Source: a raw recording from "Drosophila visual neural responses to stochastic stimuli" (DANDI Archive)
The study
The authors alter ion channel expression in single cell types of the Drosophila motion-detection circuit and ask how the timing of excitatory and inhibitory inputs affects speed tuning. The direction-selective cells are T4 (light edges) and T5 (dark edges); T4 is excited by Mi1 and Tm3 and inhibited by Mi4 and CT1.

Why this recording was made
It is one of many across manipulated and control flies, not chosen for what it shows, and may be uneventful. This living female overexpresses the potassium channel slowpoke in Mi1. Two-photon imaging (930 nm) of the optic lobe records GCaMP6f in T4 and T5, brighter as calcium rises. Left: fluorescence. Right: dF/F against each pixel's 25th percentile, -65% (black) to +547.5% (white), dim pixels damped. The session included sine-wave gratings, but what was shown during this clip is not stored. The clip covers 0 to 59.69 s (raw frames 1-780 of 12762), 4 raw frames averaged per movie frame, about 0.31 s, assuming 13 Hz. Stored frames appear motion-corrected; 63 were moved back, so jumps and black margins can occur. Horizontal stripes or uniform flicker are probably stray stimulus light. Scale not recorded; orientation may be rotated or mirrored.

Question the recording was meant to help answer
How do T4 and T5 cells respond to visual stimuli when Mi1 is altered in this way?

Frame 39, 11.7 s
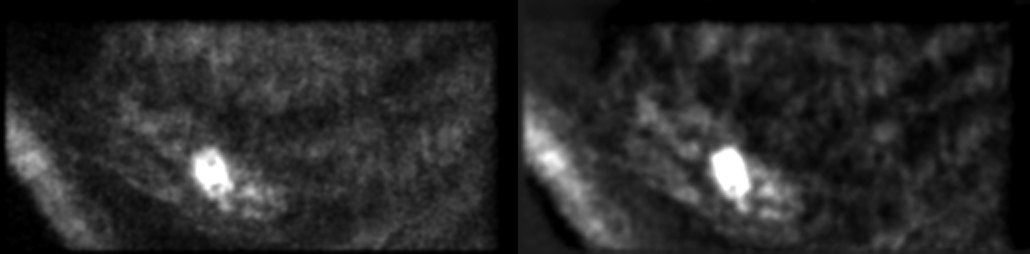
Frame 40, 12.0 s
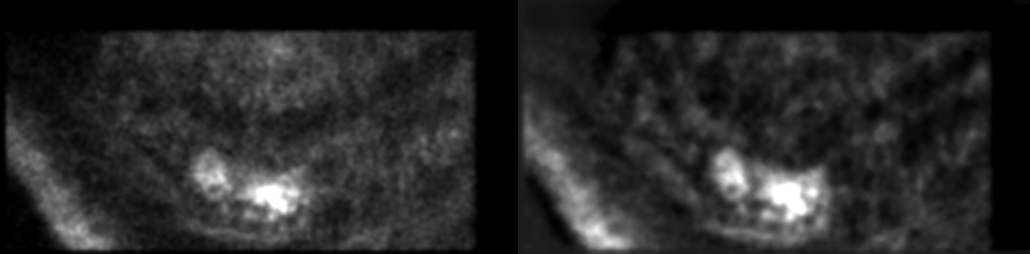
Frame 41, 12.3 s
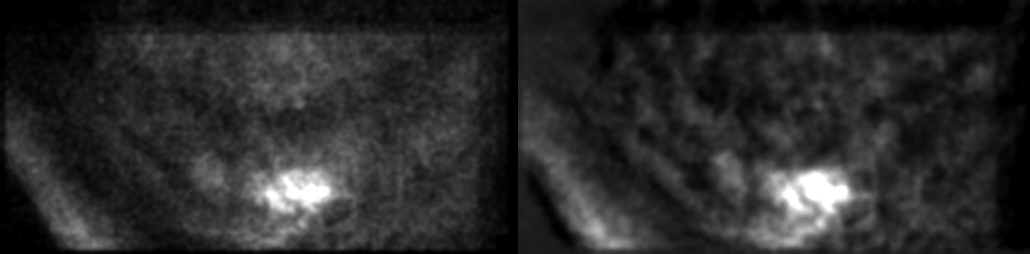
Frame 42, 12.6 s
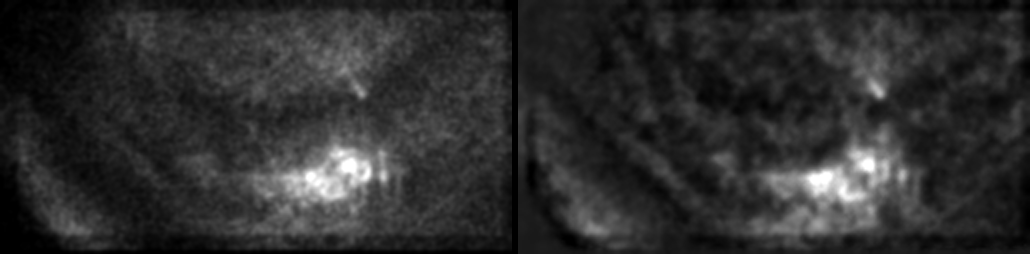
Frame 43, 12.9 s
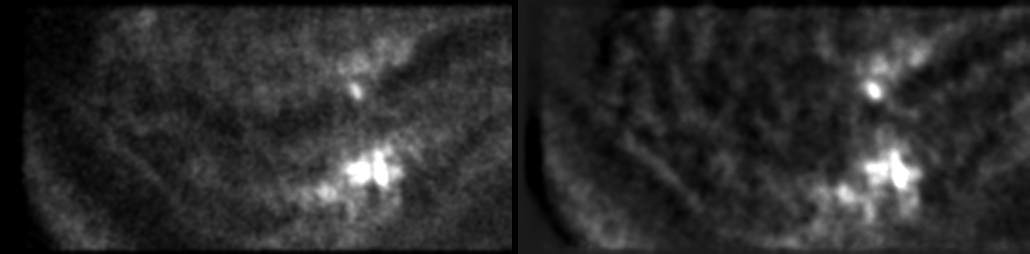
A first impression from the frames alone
The waves fit four equal stimulus epochs of about 12 s, perhaps two directions by two edge polarities. Seen: inward waves reach the middle of the lower band at about 12.6-12.9 s and 24.9 s, outward waves at about 34.8 s and 46.8 s. Same-direction passes are therefore about 12 s apart, a quarter of the 48.6 s recurrence in the notes. The passes differ in character: 1 and 3 saturate dF/F in compact groups (11.7-12.3 s, 34.8 s), while 2 and 4 are more spread out, less saturated in the sampled dF/F frames, and accompanied by a bright thin outer process (23.7 s, 47.7 s). Known: T4 prefers bright edges and T5 dark edges. Inference: passes 1 and 3 may share one polarity and 2 and 4 the other, which would separate T4 from T5 in this unlabelled-stimulus clip and give a T5 control for Mi1 slowpoke inside the same fly. Passes 1 and 3 also coincide with more brain displacement, a serious confound.

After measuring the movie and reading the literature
Four waves match light and dark moving edges
Waves of activity sweep the motion-detecting cells at nearly the same four moments in six flies (21 of 24 clearly detected), and faint background light rises around the first and third and falls around the second and fourth in the five comparison flies, so they were probably shown a light then a dark edge in each of two opposite directions.

Four waves of calcium activity cross the lower T4/T5 band of this fly: two inward, at 11.95 and 24.4 s at a common point, and two outward, at 35.0 and 47.2 s. Within each pair the lag is 12.3 s at similar speed. Inward and outward waves lie at different depths, as expected if opposite directions occupy different lobula plate layers (PMC5582866).

The waves follow the stimulus. Counting main and five other flies of mixed genotype, 21 of 24 passes are clearly detected in the predicted direction, two are at the limit and one, in the CT1 RNAi fly, is absent. Three of six movies show a clear recurrence at 48.6-48.9 s, about four times 12.2 s.

What could not be tested comes first: there is no stimulus log, no later cycle and no access to the source Methods. A substitute test uses light from the display that seems to leak into the detector. In the dimmest pixels the background climbs around pass 1, falls around 2, climbs around 3 and falls around 4, with the predicted sign at every step in all five other flies. In two of them the step is nearly equal in dim and bright tissue, as added light would be. I infer light edges for 1 and 3 and dark edges for 2 and 4. Several measurements speak against a tidy version. Additivity is poor in three flies, some brighter pixels in other6 and main step the wrong way, the background changes are unevenly spaced and the last one lags its wave. In main the first step is confounded by movement and the third is null, so its polarity rests on shared timing. Equal epochs are compatible with the wave lags but not shown by the background, and non-travelling responses leave room for further epochs.

The differences in appearance behind the idea hold up less well. Only pass 1 has a higher mean rise, and the brain was then displaced by about 21 px. Raw fluorescence saturates nearly as much in pass 4 as in 3. The thin outer process is strongest in 4 and 2 but visible in 1. Pass 3 was not notably displaced. The 1/3 advantage is slight in three flies, higher in two, and extreme (7.9) in one stable CT1 RNAi fly, a single case that the imaging plane could explain.

Whether these passes separate T4 from T5 pixels cannot be told: maps within a direction correlate positively and no repeat sets a ceiling. Sorting T4 from T5 by edge polarity is standard (PMC13211874). The result helps annotate unlabelled recordings; the biology is ordinary.

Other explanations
1. Amplitude difference is only brain displacement. For: pass 1 in main, shifted about 21 px, is the only pass with a higher mean. Against: pass 3 is little displaced; other5 is stable (at most 2.2 px) with ratio 7.9. Probability 0.6 for the size of pass 1 in main; 0.1 for the alternation across flies.
2. Same-direction passes are identical stimuli. Against: background goes up around one and down around the other in 5 of 5 others. 0.05.
3. More than four epochs, for instance vertical edges interleaved. For: non-travelling responses, uneven background transitions. Against: background rises and falls only twice per cycle. 0.2. This would leave light/dark for the four waves intact.
4. Background is out-of-focus or tonic calcium. For: peaks within waves, poor additivity in three flies, wrong-sign bright pixels in other6. Against: plateaus outlast waves by 8-10 s, additive over the field in other2 and other5. 0.15.
5. Spontaneous or locomotion-driven waves. Not compatible with shared times in six flies.

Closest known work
Nearest: PMC13211874 (opened). T4/T5 recordings began with ON and OFF edges in four directions, used to sort pixels into T4 or T5 and lobula plate layers. Same: polarity by direction as the sorter. Differs: C2/C3 silencing, other laboratory and screen, four directions, known stimulus. Left as new: only the annotation of these unlabelled clips from stray light; no new biology.
PMC5582866 (opened): T4 selective for ON, T5 for OFF, directions by lobula plate layer. Same: opposite directions at different depths. Differs: known stimuli, no manipulation.
PMC5047565 (opened): T4/T5 terminals active in sublayers by direction; gratings, no polarity.
PMC8371135 (opened): T5 contrast opponency; background only.

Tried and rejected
Thin outer process as polarity marker: present in pass 1 too. Regional T4/T5 split in main: upper region relatively stronger in 2 and 4 in the kymograph (0.29, 0.54, 0.36, 0.71), but not in the pixel maps (0.59, 0.64, 0.90, 0.89). Equal epochs from background onsets: not supported. Could not be run: folding 12762 raw frames (only 780 supplied), pixel-level T4/T5 stability (only about 11 s of the cycle repeats), stimulus log. Raw data handling: 4-frame averaging limits timing to 0.31 s but cannot make ordered waves; moved-back frames and black margins affect pass 1 in main; fixed display limits clip the brightest pixels, so saturation is a poor amplitude measure; stray light biases dF/F slightly towards light passes, which matters for ratios of 1.1-1.2 but not for 7.9; the 60 s excerpt holds barely one cycle. First script failed on an import.

